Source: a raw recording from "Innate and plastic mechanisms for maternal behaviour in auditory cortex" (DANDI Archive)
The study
Pups away from the nest emit ultrasonic distress calls, and virgin female mice can learn to retrieve them while co-housed with a mother and litter. The authors imaged excitatory or inhibitory neurons in auditory cortex of female mice during tones, pup calls and tempo-morphed calls, to ask how much call sensitivity is innate and how experience and oxytocin shape it.

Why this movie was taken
It is one of many recordings following inhibitory neurons across co-housing stages. This virgin (listed as C57BL/6) had just begun to retrieve; retrieval was tested every 12 hours. Calls morphed in inter-syllable interval were played. The label includes 71b, listed as a prototypical call; the numbers after it are probably morph settings (unsure). Sound times are not stored. In vivo two-photon imaging, one grey panel; a cell brightens as calcium rises with firing. The indicator is not named. Raw rate 3.90625 Hz (about 0.26 s per frame); 230 frames, 0 to 58.62 s, an excerpt from raw frames 1368-1601 of 2020. A centred 5-frame running mean (1.3 s) and 1.1 px smoothing blur fast events. Contrast is fixed; no motion or bleaching correction. Fine flicker is photon noise. Scale not recorded; the view may be rotated or mirrored.

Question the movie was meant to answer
Do inhibitory neurons change brightness during playback of tempo-morphed calls, and if so which cells and when?

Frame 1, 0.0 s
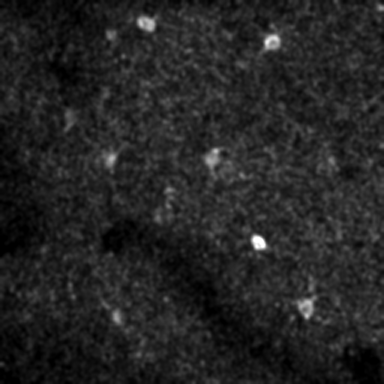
Sparse inhibitory interneurons sit here among fine neurites in the auditory cortex of a female mouse that has just begun retrieving pups. Cortical interneurons release GABA onto pyramidal cells and each other, shaping how strongly and when the circuit answers sound. When they fire, calcium enters through voltage-gated channels, and the indicator brightens, then decays as calcium is cleared. The experiment asks whether changing the interval between call syllables alters that firing, in an animal whose tuning may be shifting with experience.

About eight somata stand out from the dim neuropil. One round cell is a bright ring around a darker nucleus, as expected of an indicator kept mostly in the cytoplasm, and a tapered cell shows the bases of its dendrites. The dark oblique band is probably a blood vessel lying in or above the plane, where blood absorbs light and no labelled cells lie.

The brightest cell, compact and filled almost to its nucleus, could be firing strongly, but it could equally hold more indicator or be unhealthy with raised calcium. A single frame cannot separate these, since resting brightness mixes expression, depth and activity. It therefore sets only each cell's starting level, and no sound response can be assigned yet.

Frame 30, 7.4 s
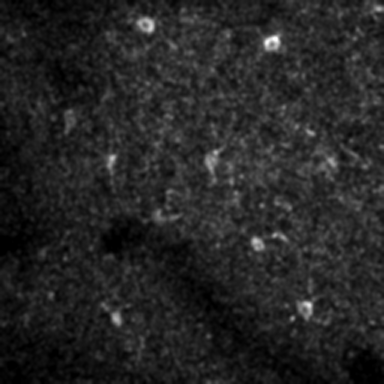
The brightest interneuron was ending a burst of firing. It stayed near its peak until about 1.3 s, fell sharply by 2.3 s, paused on a small shoulder to about 3.6 s, then settled near a third of its peak and held there to 7.4 s. That drop is what pumps and buffers produce when they clear calcium after spiking slows. The soma kept its place and shape, so a focus shift is an unlikely cause. This largely settles the earlier doubt: its starting brightness was mostly activity, not high expression or chronic overload.

A curved neurite beside it, faint at 1.3 s, stands out from 4.9 s. It may carry calcium of its own, but processes of the central cell and others also look sharper at 7.4 s, so a slight depth drift is possible.

The burst was not wholly private. The ring-like cell on the same side of the vessel peaks at about 1 s and dims with it, more weakly, so the two may share an input. The tapered cell peaks nearer 1.8 s, and the very bright round cell rises twice, near 1.5 and 5.5 s. A patch of neurite mesh around the burst cell also brightens briefly near 4 s. Without sound times, any of this could be call-evoked or spontaneous.

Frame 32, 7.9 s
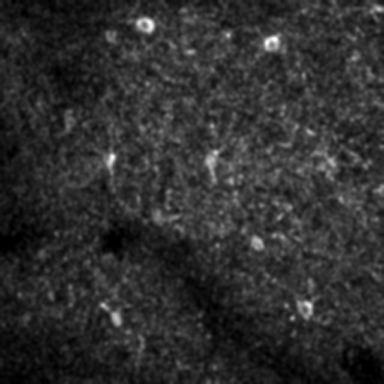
The inhibitory network is starting a shared rise in activity. Between 7.4 and 7.9 s the mesh of labelled dendrites and axons brightens by nearly half, on both sides of the vessel. The small tapered interneuron above the vessel and the process of the cell on the vessel's far side also strengthen, and a faint round soma emerges beside the ring-shaped cell. Calcium entering many dendrites and axons together would do this if a sound or an arousal change recruited the network.

Movement alone explains this poorly. The vessel's shadow stays where it was, and the formerly brightest cell and the very bright round cell hold their levels, so neither a general gain in light nor a new plane accounts for a rise seen nearly everywhere. The tissue did slide sideways just beforehand, by about a twentieth of a soma's width, and the curved neurite beside the formerly brightest cell fades as others appear, so a small movement accompanies the rise.

Movement and arousal often coincide in awake mice. Averaging also spreads a sudden event into earlier frames, so the true onset may be slightly later. No call response can be assigned yet.

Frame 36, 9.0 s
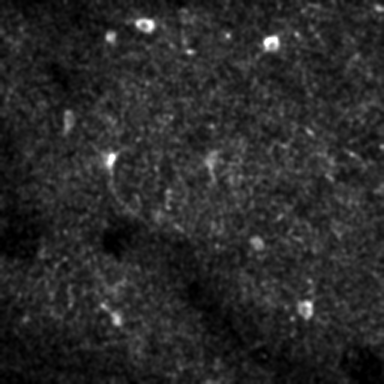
The shared rise in the inhibitory network was a single brief volley. The neurite mesh peaks at 8.2 s, about one and a half times its resting level, and is half-way back by 9.0 s. With averaging allowed for, the event lasted about a second or little more, as expected when many dendrites and axons fire briefly and then clear their calcium.

The somata follow more slowly and not all together. The ring-shaped cell peaks with the mesh and then eases, while its faint round neighbour peaks near 9.0 s. The tapered interneuron above the vessel keeps brightening in place, with its curved process traceable toward the vessel edge, and the elongated soma near it and the very bright round cell also strengthen. A soma integrates more calcium and clears it more slowly than a thin process, which fits that lag. The central cell loses its fine dendrites as the mesh dims.

The somata hardly move sideways and the vessel keeps its place, so this looks more like recruitment than a shifting plane, though a small depth change could sharpen some processes. Without sound times the volley cannot be tied to a call.

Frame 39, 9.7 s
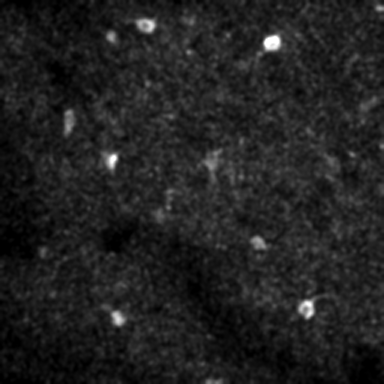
Selected interneurons go on brightening after the network volley has ended, so activity is now confined to particular cells. The neurite mesh is back near its resting level by 9.7 s, yet the very bright round interneuron climbs to its highest level so far, the cell across the vessel brightens as its process fades with the mesh, and the tapered cell's soma peaks near 9.5 s while its curved process disappears. Thin processes clear calcium faster than somata, so their order of fading fits activity; a slight depth shift may add to the loss of processes.

The ring-like soma on the tapered cell's side of the vessel is also brightening, and a thin curved neurite becomes traceable from it. This neurite belongs to that cell and lies well away from the one that faded beside the formerly brightest cell at 7.9 s, so its appearance is best read as calcium spreading along a process of an active cell.

The very bright round cell's dark centre fills in, but its rim is at the top of the display range, so the filling is weak evidence either way. No call can be linked to these changes.

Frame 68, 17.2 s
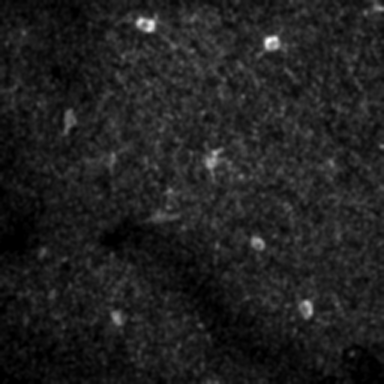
Several interneurons are firing at separate times, in at least two groups rather than one network volley. The clearest event is in the small round cell on the near side of the vessel: its soma doubles in brightness at about 10.8 s and is back near its starting level by 12.3 s. The ring-like cell with the curved neurite peaks and dims alongside it, as it did near 1 s, so the two may share an input. The tissue slipped very slightly sideways near 10.5 s, but most other somata do not flare then, which argues against movement as the cause.

The tapered cell drops sharply by 11.0 s and stays low, as calcium clearance would produce. The very bright round cell dips, recovers to a second plateau near 13 s, and only then falls to about half by 15 s, with its dark nucleus reappearing.

A second group rises together between 13 and 14.5 s. The cell across the vessel more than doubles its 11–12 s mesh-free starting glow of early in the recording, the small soma nearer the vessel on that side flares, and the flattened vessel-edge cell with its straight process, the broad soma beside the central cell and the elongated soma brighten too. The mesh hardly changes, so these cells may form a co-active set. Small depth shifts could contribute, and none can be tied to a call.

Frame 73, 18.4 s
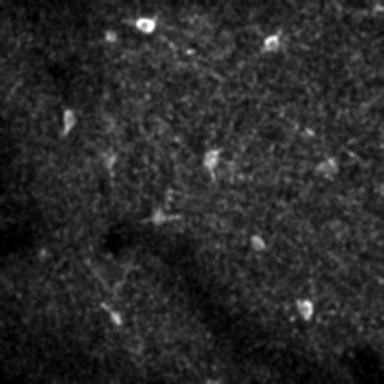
The inhibitory network is entering a second shared rise, which starts at about 17.9 s and is strong by 18.4 s. The neurite mesh brightens on both sides of the vessel, the cell across the vessel gains its short process and fainter forked neurites, and the faint round soma beside the ring-shaped cell re-emerges. Much the same set appeared together at 7.9 s, and the fine pattern of lit neurites is again similar, so the same dendrites and axons are probably recruited each time.

Somatic firing joins in unevenly. The ring-shaped cell brightens in place with its nucleus still dark, and its faint neighbour, the elongated soma, the central cell, the broad soma beside it and the flattened vessel-edge cell rise too. The very bright round cell and the small round cell near the vessel do not, so the rise is not a general gain in light.

The vessel's shadow and the somata keep their places, which leaves movement in depth a minor rival rather than the likely cause. Sound, or arousal that recruits the whole network, could drive the rise, and the two cannot be separated here.

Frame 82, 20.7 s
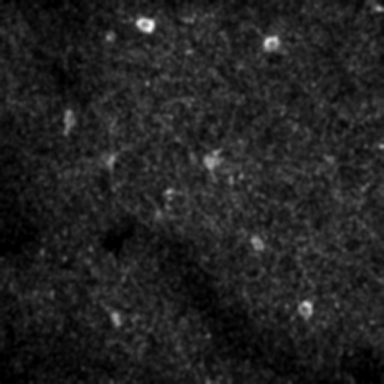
The second shared rise in the inhibitory network peaks and ends as another brief volley. The neurite mesh is brightest at 19.2 s, about 1.4 times its resting level, is half-way down by 20.0 s and nearly back by 20.7 s, much as after 8.2 s. The forked neurites across the vessel fade with it, as thin processes do when they clear calcium.

The somata split in time. The ring-shaped cell peaks with the mesh and then loses about a quarter of its signal, so its brightness here was a response on top of a bright resting level. Its faint neighbour follows the same course more steeply, and the tapered cell rises late and modestly. The flattened vessel-edge cell and the broad soma beside the central cell were already falling by 19 s, so they belong to a different time course. The very bright round cell stays low throughout.

A thin neurite appears above the central cell while others fade, so a slight depth change may be mixed in. The two volleys came about ten to eleven seconds apart, but two cannot establish a rhythm, and sound, arousal or stirring could produce either.

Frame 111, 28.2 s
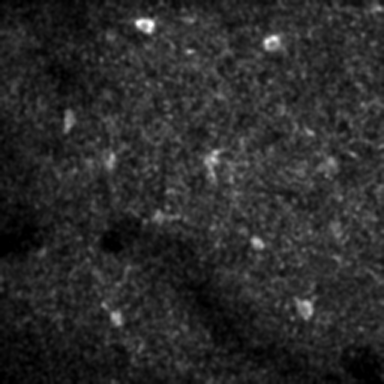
The inhibitory network is entering a third shared rise after about six quieter seconds. From about 27.7 s the neurite mesh strengthens across the field, the forked neurites and short process across the vessel return, and the central cell's branch sharpens. With onsets near 7.5, 18 and 28 s, the spacing is close to ten seconds, and the same fine neurites light each time.

That spacing makes regularly timed playback, or arousal it provokes, plausible. Other recordings support this: in the same mouse after five days of co-housing and in another mouse, both hearing prototypical calls, the largest mesh rises fell at the same point of a repeating 40-frame (10.24 s) count as here. Other tempo-call recordings showed no such clear locking, and without sound times the link stays an inference.

The faint neighbour of the ring-shaped cell does not rise this time and the ring-like near-side soma shows stubby processes, so recruitment varies between volleys or the plane shifts slightly.

Earlier, the small round cell by the vessel and that ring-like soma brighten together at about 22.4 s, then dim by 23.8 s. This modest event, probably firing, repeats the pairing at 11.0 s and again trails a network volley by a few seconds.

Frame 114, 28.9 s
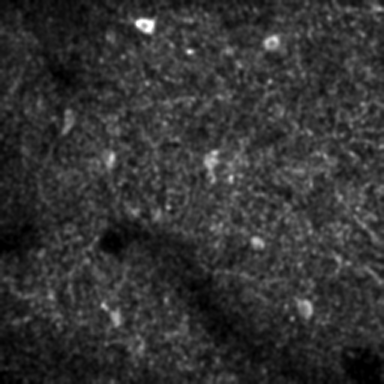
The third shared rise is at its height, and it is the strongest so far: the neurite mesh reaches nearly 1.6 times its resting level at 28.9 s, on both sides of the vessel. The response repeats the earlier ones in its parts. The short process and forked neurites across the vessel glow while the soma there dims slightly, so calcium rises in thin processes more than in that cell body. The tapered cell brightens and regains its thin curved process toward the vessel, last traced near 9.0 s. Such repetition fits the same inputs being driven again, by sound or by the arousal or small movement a sound can provoke; in other mice, brief sounds evoke stereotyped body movements (PMC9905016).

The ring-shaped cell, now the brightest, is the best somatic candidate: its cytoplasm strengthens in place, as it did near 8.4 and 19.2 s. Its shrinking dark nucleus adds little, because the rim nears the top of the display range.

The flattened vessel-edge cell fades and the broad soma beside the central cell sinks into the mesh, and the near-side ring-like soma does not rise. Some cells therefore stay out of the volley, and a slight depth shift may contribute to their fading.

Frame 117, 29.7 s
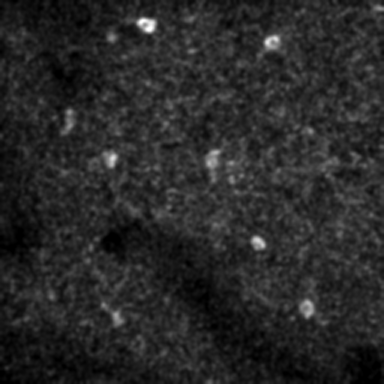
The third shared rise is ending as calcium clears from the neurite mesh. The mesh and the straight neurites on the near side of the vessel hold until about 29.2 s and have lost roughly half of their rise by 29.7 s, the same pace as the two earlier endings. The 1.3 s averaging would turn even an abrupt stop into a decline of this length, so its speed alone cannot separate clearance from movement; the repeated pattern and steady vessel favour the network volley simply ending.

The ring-shaped cell dims with the mesh as its dark nucleus widens, which fits falling calcium after its rise at 28.9 s. The tapered cell stays raised, and the cell across the vessel dims.

Against this general fall, the small round cell near the vessel brightens by about half between 29.2 and 29.7 s and is still climbing. It is the best candidate for firing that trails the volley, as at 11.0 and 22.4 s. The tissue is beginning to slide slightly sideways, however, so part of its rise could be sectioning. Arousal or sound could contribute, but neither is shown.

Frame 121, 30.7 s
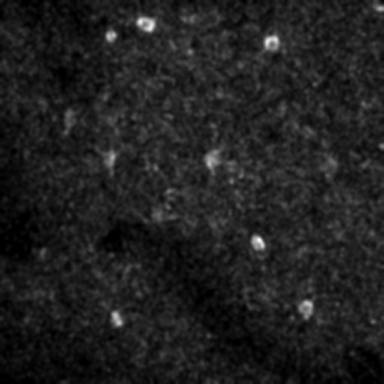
The inhibitory network has returned to its resting level after the third volley, while a few interneurons show their own later activity. The neurite mesh is back to baseline by 30.7 s and the ring-shaped cell settles with it. The small round cell by the vessel rises to a peak near 30.5 s, close to twice its level at 29.2 s, and has just begun to ease. A rise over about a second in one soma fits a short burst, and it again trails a network volley by two to three seconds.

The faint round soma beside the ring-shaped cell strengthens steadily to 30.7 s, and the cell across the vessel brightens as its process fades. A soma can stay bright longer than a thin process after firing, as these cells did near 9.5 s. The tapered cell's curved process fades and its soma dims, as calcium clearance would produce.

Movement still clouds the reading. The whole field slips sideways by about a twentieth of a soma's width near 30.2 s, and the central cell loses its lower branch as its soma broadens, so a small change of plane may add to the rises. No call response can be assigned.

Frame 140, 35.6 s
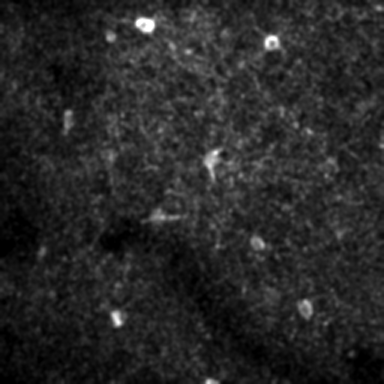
A regional rather than network-wide rise is building in the inhibitory cells. The neurite mesh strengthens mainly between 34.8 and 35.6 s, chiefly in the central zone toward the ring-shaped cell, and much less across the vessel, unlike the earlier field-wide volleys. It comes about seven seconds after the last onset, so it is probably a separate, spontaneous or arousal-linked event rather than a break in their ten-second spacing.

Somata lead the mesh. The ring-shaped cell brightens in place from about 33.3 s, the cell across the vessel climbs, the central cell sharpens with its two processes, and the flattened vessel-edge cell regains its straight process. The tapered cell takes no part and sinks almost into the mesh. Another soma appears at the field edge. The vessel stays put and the cells keep their positions, so shared excitation of a subset is more likely than a change of plane, although slight depth drift cannot be excluded.

Before this, the small round cell by the vessel dims by 32.3 s, as calcium clearance after its rise near 30.5 s would produce. It shows a small bump near 33.3 s, close to one in the near-side ring-like cell, as the tissue slips slightly. The very bright round cell rises modestly near 32.5 and 34.8 s. No call can be linked to these.

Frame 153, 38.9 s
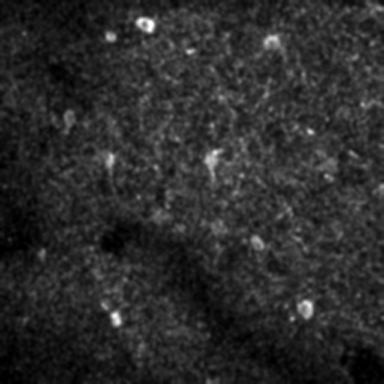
Two different events follow each other here. First, a subset of interneurons fires together. The cell across the vessel is at its strongest, with a plateau from 36.1 to 36.9 s; the small soma nearer the vessel on that side rises about fourfold, peaking near 36.6 s and fading through 38.4 s. The ring-shaped cell, its faint neighbour, the central cell and the elongated soma are also high, and a soma on the near side appears briefly near 37 s. All do so in place, and several of them rose together near 13 to 14 s, so they may form a recurring co-active set. The regional mesh rise and the flattened vessel-edge cell peak near 36.1 s and fade by 37.4 s.

Then, from about 38.1 s, the mesh brightens across the whole field, with the tapered cell's curved process and the short process across the vessel again in view. This is the field-wide volley seen three times before, about ten seconds after the last, so the ten-second spacing holds and the 36 s event is the exception.

The very bright round cell dims and opens into an arch, and the tissue slips slightly near 38 s, so a small change of plane is mixed in. The small round cell brightens modestly near 37.6 s with its near-side partner. Neither event can be tied to a call.

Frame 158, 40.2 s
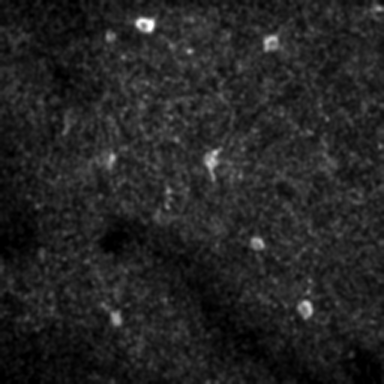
The fourth field-wide volley of the inhibitory network peaks at about 39.2 s and is ending. The neurite mesh reaches roughly 1.3 times its resting level, then weakens progressively and is much dimmer by 40.2 s, close to the pace of the three earlier endings. Calcium clearing from many thin dendrites and axons after a short burst of input fits that pace.

The ring-shaped cell behaves differently from the mesh: it rises in place from about 39 s and is still high at 40.2 s, so its soma outlasts the volley, while its faint neighbour fades. The tapered cell brightens with the mesh and then dims, again losing its curved process. The cell across the vessel dims steadily in place, which fits calcium clearing after its strong activity near 36.5 s.

The very bright round cell, now dim, closes from an arch into a complete ring and loses its descending process. That part is probably a small change in the plane cutting it. The vessel and the other somata keep their positions, so movement looks minor. No call response is shown.

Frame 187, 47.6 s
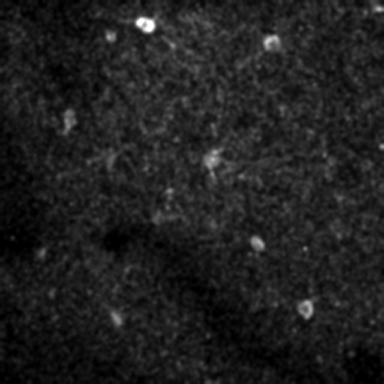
The small round interneuron beside the vessel probably fires a brief burst, its strongest since the flare at 11.0 s. It climbs through 45.6 s, nearly doubles by 46.1 to 46.6 s with its soma filled, and is near its earlier level by 47.6 s. Calcium entry during spiking followed by clearance fits that speed. The whole field slips sideways at the same moment by about a twentieth of a soma's width, as it did near 10.5 and 30.2 s. A comparable slip at 15.4 s came with only a small rise, so slipping alone probably does not make the flare, but the two may be linked, for example if the cell fires when the mouse stirs.

The lower near-side soma and the small round cell both brighten around 41.5 to 42.5 s, but the lower cell is not raised during the flare. They may share some input without always firing together.

Near 45 s the broad soma beside the central cell, the central cell, the flattened vessel-edge cell, the small soma across the vessel and another faint soma are raised together, then fade by 46.3 s, a weaker version of the set active near 36.5 s. The ring-shaped cell begins a steep rise at about 46.6 s and is much brighter by 47.6 s. No call can be linked to these.

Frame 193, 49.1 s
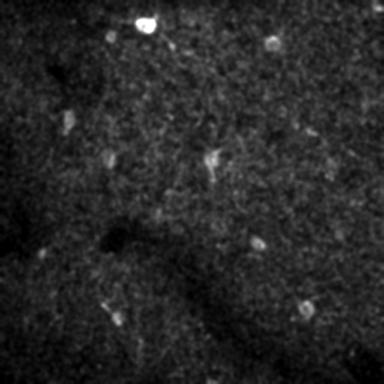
The inhibitory network enters a fifth field-wide volley, the mesh rising from about 48.4 s and steeply to 49.1 s, as the cell across the vessel regains its short process. That process has lit in every field-wide volley and not during the regional event near 36 s, so it reports the same recurring drive. A beaded neurite also appears beyond the central cell.

Field-wide onsets near 7.5, 18, 28, 38 and 48.5 s form a roughly ten-second series, with the regional event near 36 s lying outside it. Its regularity makes timed playback the likely driver, directly or through the small movements and arousal that sounds can evoke in mice (PMC13326863), though sound times are needed to prove it.

The ring-shaped cell, now the brightest, is the strongest somatic candidate. Its soma brightens in place from about 46.6 s, before the mesh rises, and doubles its level by 48.4 s. Its dark nucleus seems to vanish partly because the display is saturated there. An early start means sound alone may not explain it. The tapered cell rises modestly, the very bright round cell is dim, and the small round cell by the vessel does not flare.

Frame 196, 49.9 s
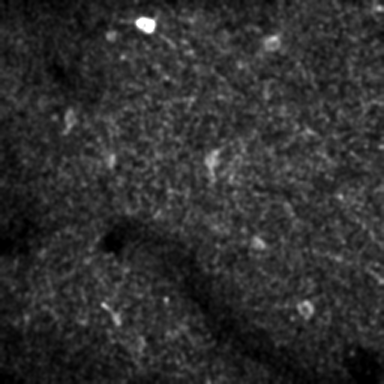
The fifth field-wide volley reaches its peak, with the neurite mesh at about 1.45 times its resting level at 49.9 s on both sides of the vessel. Fine neurites and a punctum stand out between the central cell and the field edge, and another punctum appears across the vessel, as calcium fills many thin dendrites and axons together. The fine pattern resembles the earlier volleys, most closely the one near 29 s, so much the same processes are probably driven again.

Somata and processes part company. Across the vessel the short process is near its brightest while its soma narrows and dims, and the small soma nearer the vessel fades into the mesh. The lower near-side soma opens around a clearer dark nucleus and the small round cell stays low, so not every labelled cell joins in. A slight change of plane may add to the altered outlines.

The ring-shaped cell holds a high plateau in place as its faint neighbour dims. Its nucleus cannot be read because the soma saturates the display, but its steady outline and level favour sustained firing. Whether a call drives it is not shown.

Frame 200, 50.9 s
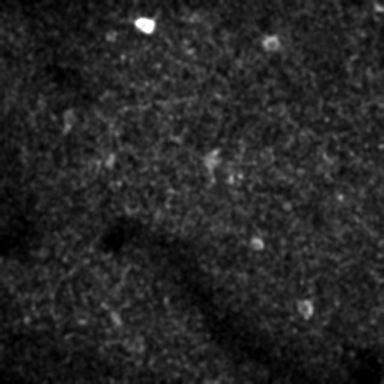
The fifth field-wide volley is ending as calcium clears from the inhibitory mesh. The neurites are still bright at 50.2 s, then dim progressively across the field, and by 50.9 s about half of the rise has gone, two seconds after it began. The cell across the vessel loses its process along with the mesh, as in every earlier ending, and its soma stays dim.

Some detail does not follow simple clearance. Two puncta sharpen beside the central cell's descending process from 50.2 s, and a faint elongated neurite nearby becomes a round spot, as a process does when cut crosswise. A small change of plane is therefore probably mixed in, although the vessel and somata keep their places. The long neurite toward the field edge and the one leaving the ring-shaped cell fade.

The ring-shaped cell holds its high level while the mesh falls. A cell body that outlasts the volley fits sustained firing of its own, or slow clearance from a large soma. The small round cell by the vessel changes little, with only a tidier outline. No call response can be assigned to a single cell.

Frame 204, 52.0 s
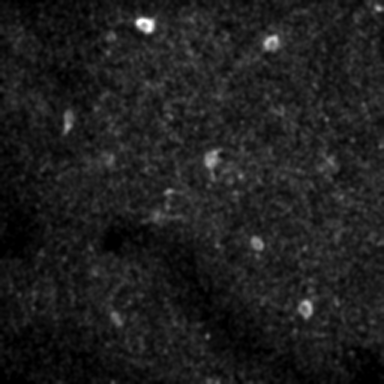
The inhibitory network settles back to rest after the fifth volley, and the ring-shaped cell follows it late. The neurite mesh is back to its resting level by 51.7 s. The ring-shaped cell, on a plateau until about 51 s, then loses roughly a quarter of its signal by 52.2 s in place and with its outline unchanged, as its dark nucleus reopens. Calcium clearing after spiking slows is the simplest reading, and it supports the plateau having been firing.

Other cells rise as the mesh falls. The flattened vessel-edge cell and its straight process emerge steadily from 51.2 s, with a hooked neurite beside them, while the tapered cell fades into the mesh. The broad soma beside the central cell also returns, as it did after earlier volleys. They could be cells that are quiet, or inhibited, during the volley; a small change of plane would look similar, and both cannot be separated here.

The very bright round cell strengthens modestly in place with its nucleus still dark, and the lower near-side and elongated somata do too, so some firing is possible. The small round cell does not flare, and no call response is shown.

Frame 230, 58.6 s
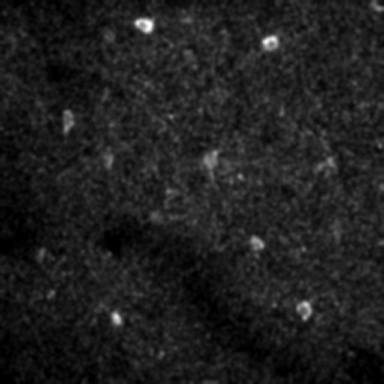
The cell across the vessel probably fires over the last few seconds. It is dim at 52.0 s, strengthens gradually in place to a modest level by 55 s, then nearly doubles to a peak near 56.8 s and eases by 58.6 s. Calcium building up during spiking and then clearing fits this, and no mesh-wide brightening accompanies the peak. The small soma nearer the vessel on that side rises and falls with it, as it did near 14 and 36.5 s, so the two probably share an input.

The tapered cell and the elongated soma rise within about a second of them, and the broad soma beside the central cell is raised too, which again suggests a co-active set. Depth drift remains a rival: the field creeps slightly sideways over this interval, and the flattened vessel-edge cell is clearest near 54.5 s and then weakens.

The ring-shaped cell makes a smaller second rise near 54.8 s and then fades, the very bright round cell brightens modestly by 58 s, and the small round cell does not flare. The excerpt therefore shows cell-specific firing besides the regular network volleys, but without sound times it cannot show that call tempo drives either.

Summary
GABA-releasing interneurons shape how auditory cortex answers sound, and calcium entering as they fire brightens the indicator. Two kinds of activity appear. First, the mesh of inhibitory dendrites and axons brightens across the whole field, by about 1.3 to 1.6 times, in five short volleys peaking at 8.2, 19.2, 28.9, 39.2 and 49.9 s. Each lasts under two seconds after averaging, and a process across the vessel lights every time. The ring-shaped cell and the tapered cell tend to rise with them.

Second, particular cells fire at other times. The small round cell beside the vessel was brightest at 0.0–1.3 s and flared again near 10.8 and 46.2 s, with smaller rises near 22.4, 30.5, 37.6 and 41.7 s. The cell across the vessel and a small soma nearer the vessel rose together near 14, 36.5 and 56.8 s, the middle event with a regional mesh rise. The ring-shaped cell made a long rise from 47 to 51 s.

Movement was present but small. The field slipped sideways by no more than about a tenth of a soma's width, and the vessel stayed put. Several bright somata did not rise in the volleys, so neither a gain in light nor a change of plane explains them well. Slight depth shifts probably altered the outlines of some processes and cells.

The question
In part, yes. Inhibitory neurons did change brightness during playback. The network volleys are the best candidates for a sound-driven response: they recur about every ten seconds and keep a constant place in a 40-frame (10.24 s) cycle. In two other recordings, from this mouse after five days and from another mouse, both hearing prototypical calls, the largest mesh rises fell at the same point of that cycle. Three further tempo-call recordings did not show it clearly. Among the cell bodies, the tapered cell and the ring-shaped cell followed the cycle best; the small round cell and the cell across the vessel were not clearly tied to it.

Whether the volleys answer the calls themselves, or arousal and movement that calls provoke, is not settled. Dependence on call tempo is not answered at all, because sound times and the tempo of each trial are missing.

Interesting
1. The ten-second volleys are probably evoked by playback. Confidence is moderate. In other mice, sounds evoke small stereotyped body movements (PMC9905016), and many auditory cortex neurons respond differently when similar whisker movements are spontaneous or sound-evoked (PMC13326863). Sound times, silent control trials and face video would separate sound from movement.

2. The small round cell often rises when the field slips slightly sideways, including at 10.5, 30.2 and 46.3 s. It may fire when the mouse stirs, or movement may add to its apparent rise. A similar slip at 15.4 s gave only a small rise, which favours real firing. Confidence is moderate that it fires and low for the cause. An activity-independent second label would test this.

3. The cell across the vessel and the small soma near it rose together three times outside the volleys, often with the elongated soma or the broad soma beside the central cell. They may share an input, or be coupled by gap junctions, which in young mouse somatosensory cortex link interneurons both within and between two functional types (PMC5511827). Confidence is moderate for co-activity and low for coupling. Longer depth-corrected imaging, then paired recordings, would test it.

